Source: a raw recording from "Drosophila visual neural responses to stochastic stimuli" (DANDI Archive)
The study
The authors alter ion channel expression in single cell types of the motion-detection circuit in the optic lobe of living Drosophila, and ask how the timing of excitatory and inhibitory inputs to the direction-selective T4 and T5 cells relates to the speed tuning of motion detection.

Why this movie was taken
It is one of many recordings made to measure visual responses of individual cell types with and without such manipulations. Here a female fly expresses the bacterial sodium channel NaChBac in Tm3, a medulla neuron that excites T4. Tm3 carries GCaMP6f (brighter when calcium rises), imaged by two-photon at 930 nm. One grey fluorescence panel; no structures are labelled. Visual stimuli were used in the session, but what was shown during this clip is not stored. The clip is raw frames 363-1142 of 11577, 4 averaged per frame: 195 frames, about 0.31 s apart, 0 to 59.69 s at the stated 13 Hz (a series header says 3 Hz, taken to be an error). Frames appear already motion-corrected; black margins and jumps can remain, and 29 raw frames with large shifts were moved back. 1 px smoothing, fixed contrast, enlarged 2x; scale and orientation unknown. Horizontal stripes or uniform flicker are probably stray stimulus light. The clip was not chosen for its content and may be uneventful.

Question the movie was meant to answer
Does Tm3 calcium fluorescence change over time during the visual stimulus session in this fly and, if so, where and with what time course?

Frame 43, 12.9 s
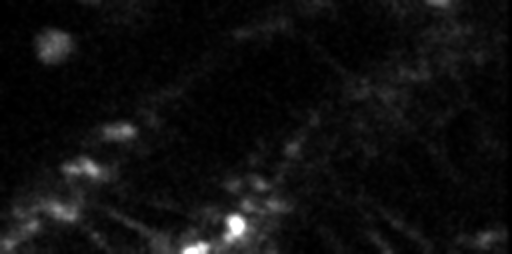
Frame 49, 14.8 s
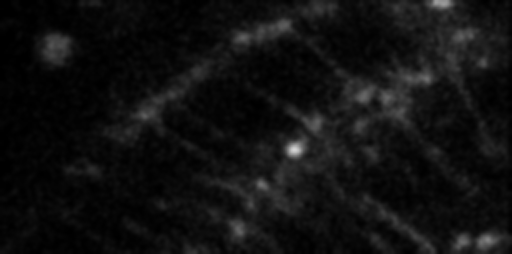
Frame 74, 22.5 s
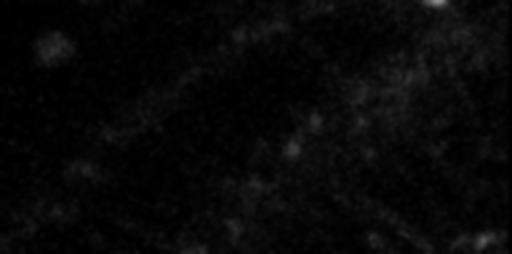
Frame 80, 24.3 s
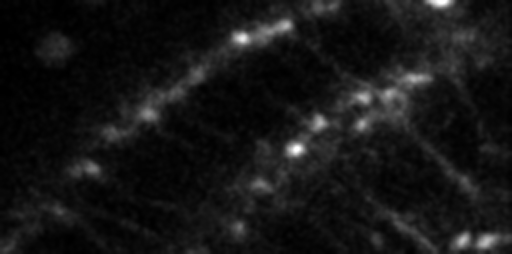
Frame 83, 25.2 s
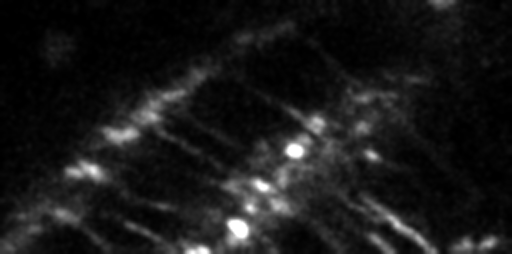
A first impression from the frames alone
Soma timing relative to the arbors reverses with sweep direction, as if its column lies beyond the lower-left field edge. Seen: the probable soma brightens before the imaged columns in the two sweeps that start at the lower-left end (10.5-12.3 s before 12.3-14.8 s; 49-51.7 s before 51.4-53.8 s). In the opposite sweep it is near its dimmest while the diffuse end is bright at 24.3 s, and peaks only around 26.2-26.5 s, after the lower-left end at about 25.8 s. A fixed somatic lag or purely response-locked focal movement would not readily reverse sign. Inference: it may belong to a neuron whose column lies outside the imaged field on the lower-left side, with slow somatic decay added. Established: medulla columns are retinotopic. Only three sweeps are available, the frame at 25.2 s is partly missing at the soma, and the weak preludes overlap its early rises.

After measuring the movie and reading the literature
Cell body's timing flips with sweep direction
In one fly, an isolated cell body lit up before the imaged nerve columns in two sweeps of activity and after them in the one opposite sweep, as expected if it belongs to a column that is not in the picture.

Not tested: no z-stack to trace the cell, no stored stimulus, and only three row-wise sweeps in this excerpt, one of them reversed. The location of the missing column is therefore open.

In the medulla each column serves one point in visual space, so a moving edge lights neighbours in turn (established). Cell bodies lie in a cortex around the layered arbors (PMC5991427), and one seen beside a strip may serve a column elsewhere. The reader saw one isolated round profile, probably a soma, change its order with sweep direction.

That is in the pixels, in 3 of 3 sweeps. The soma half-rises at 11.55 and 50.62 s, 0.9 s before the earliest inner column, in the two sweeps from the lower left. In the single reverse sweep it rises at 25.8-26.0 s, 0.8-1.0 s after the last inner column, at all three thresholds. A fixed delay cannot do this. Averaging four raw frames (0.31 s) is too coarse to matter for 0.8-1.0 s and cannot reverse order. The stored registration jumps hide part of the reverse rise, bracketed by 24.9-26.15 s, but both early rises finish before the lost frames. The excerpt limits the count. Two fainter profiles flip likewise against the inner row, some by less than a frame.

The second fly gives partial support. In rec_15983390 one soma lags mid-row by 0.42 s in one direction and leads it by 0.20 s in the other, but it fires after the first column, inside the strip's own time span. The other profile there does not flip. So 1 of 2 profiles and 1 of 1 testable movies agree, and only in the weaker form. I withdraw the near-zero somatic lag to full-field events, since neighbouring tissue brightens too.

The best reading, at about 75%, is a receptive field displaced from the imaged columns. The lower-left edge, at about 30%, fits the inner row, where one position about 190-240 px outside explains all three sweeps, but with two parameters for three points. The outer row does not fit well, and in the event at 31.4 s the soma trails. A column out of the plane, crossed obliquely, fits as well. A third possibility is that the soma answers weak preludes: its rise coincides with their upper-right peak, and first-prelude steps are similar in both directions (8.7 and 6.6).

The paper could not be opened; its abstract does not mention somata. No opened paper reports this. It is real in one fly but follows from ordinary retinotopy. Its use is a warning not to assign a soma to the nearest column.

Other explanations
1. Column above or below the focal plane, oblique motion (about 45%, inside the 75%). For: one plane cuts a 2D map; E3 does not fit one axis. Against: nothing decisive.
2. The soma answers the weak preludes and belongs to an in-field column, or the pattern repeats so position is known only modulo its spacing (about 15%). For: its fastest rise coincides with the UR prelude peak at about 12.0 and 51.0 s, and the first-prelude steps are similar in E1 and E2 (8.7, 6.6). Against: the E2 main rise comes 2-3 s after the prelude; in other4 the arbors show no prelude before either sweep, but there the soma also does not lead the strip.
3. Fixed delay or slow integration in the main movie: below 3%; the sign changes. For the x = 503 profile in other4 it fits.
4. Focus, registration or averaging: about 3%.
5. A non-Tm3 cell or another contrast polarity: about 4%, not excluded.

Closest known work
Nearest opened: PMC5991427 (passages), medulla cell bodies lie in the cortex surrounding the layered, columnar neuropil. Same: anatomy that separates a soma from its arbor. Differs: no functional timing. What is left as new is one soma whose order against the arbors reverses with sweep direction.
PMC5435463 (opened, passages): T4 connectome; most Tm3 cells extend beyond the imaged volume. Differs: arbors, electron microscopy.
PMC6823504 (opened, one passage): uses known measurement times to recover receptive fields; not somata against columns.
PMC12346307 (opened) and PMC7485980 (opened): nothing on soma timing in the passages returned.
PMC7188892: opening only, not opened.
No paper found reports this for Tm3; the search covers titles and abstracts of open papers only.

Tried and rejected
Fixed-lag model (spread 1.6 s). Focus: soma centroid steady within a few px. Deconvolution with 6 and 8 s decay: same rises, noisy. Outer-row extrapolation: unstable; the inner row was preferred after seeing the control. My earlier use of near-zero soma lag to full-field events in other4 is withdrawn: tissue beside the soma brightens at the same moments (e.g. 22.6 to 47.9 while the soma goes 46 to 77), so bleed-through may set that timing. Blob search in the remaining movies gave no slow, soma-like profile with a clear lag.

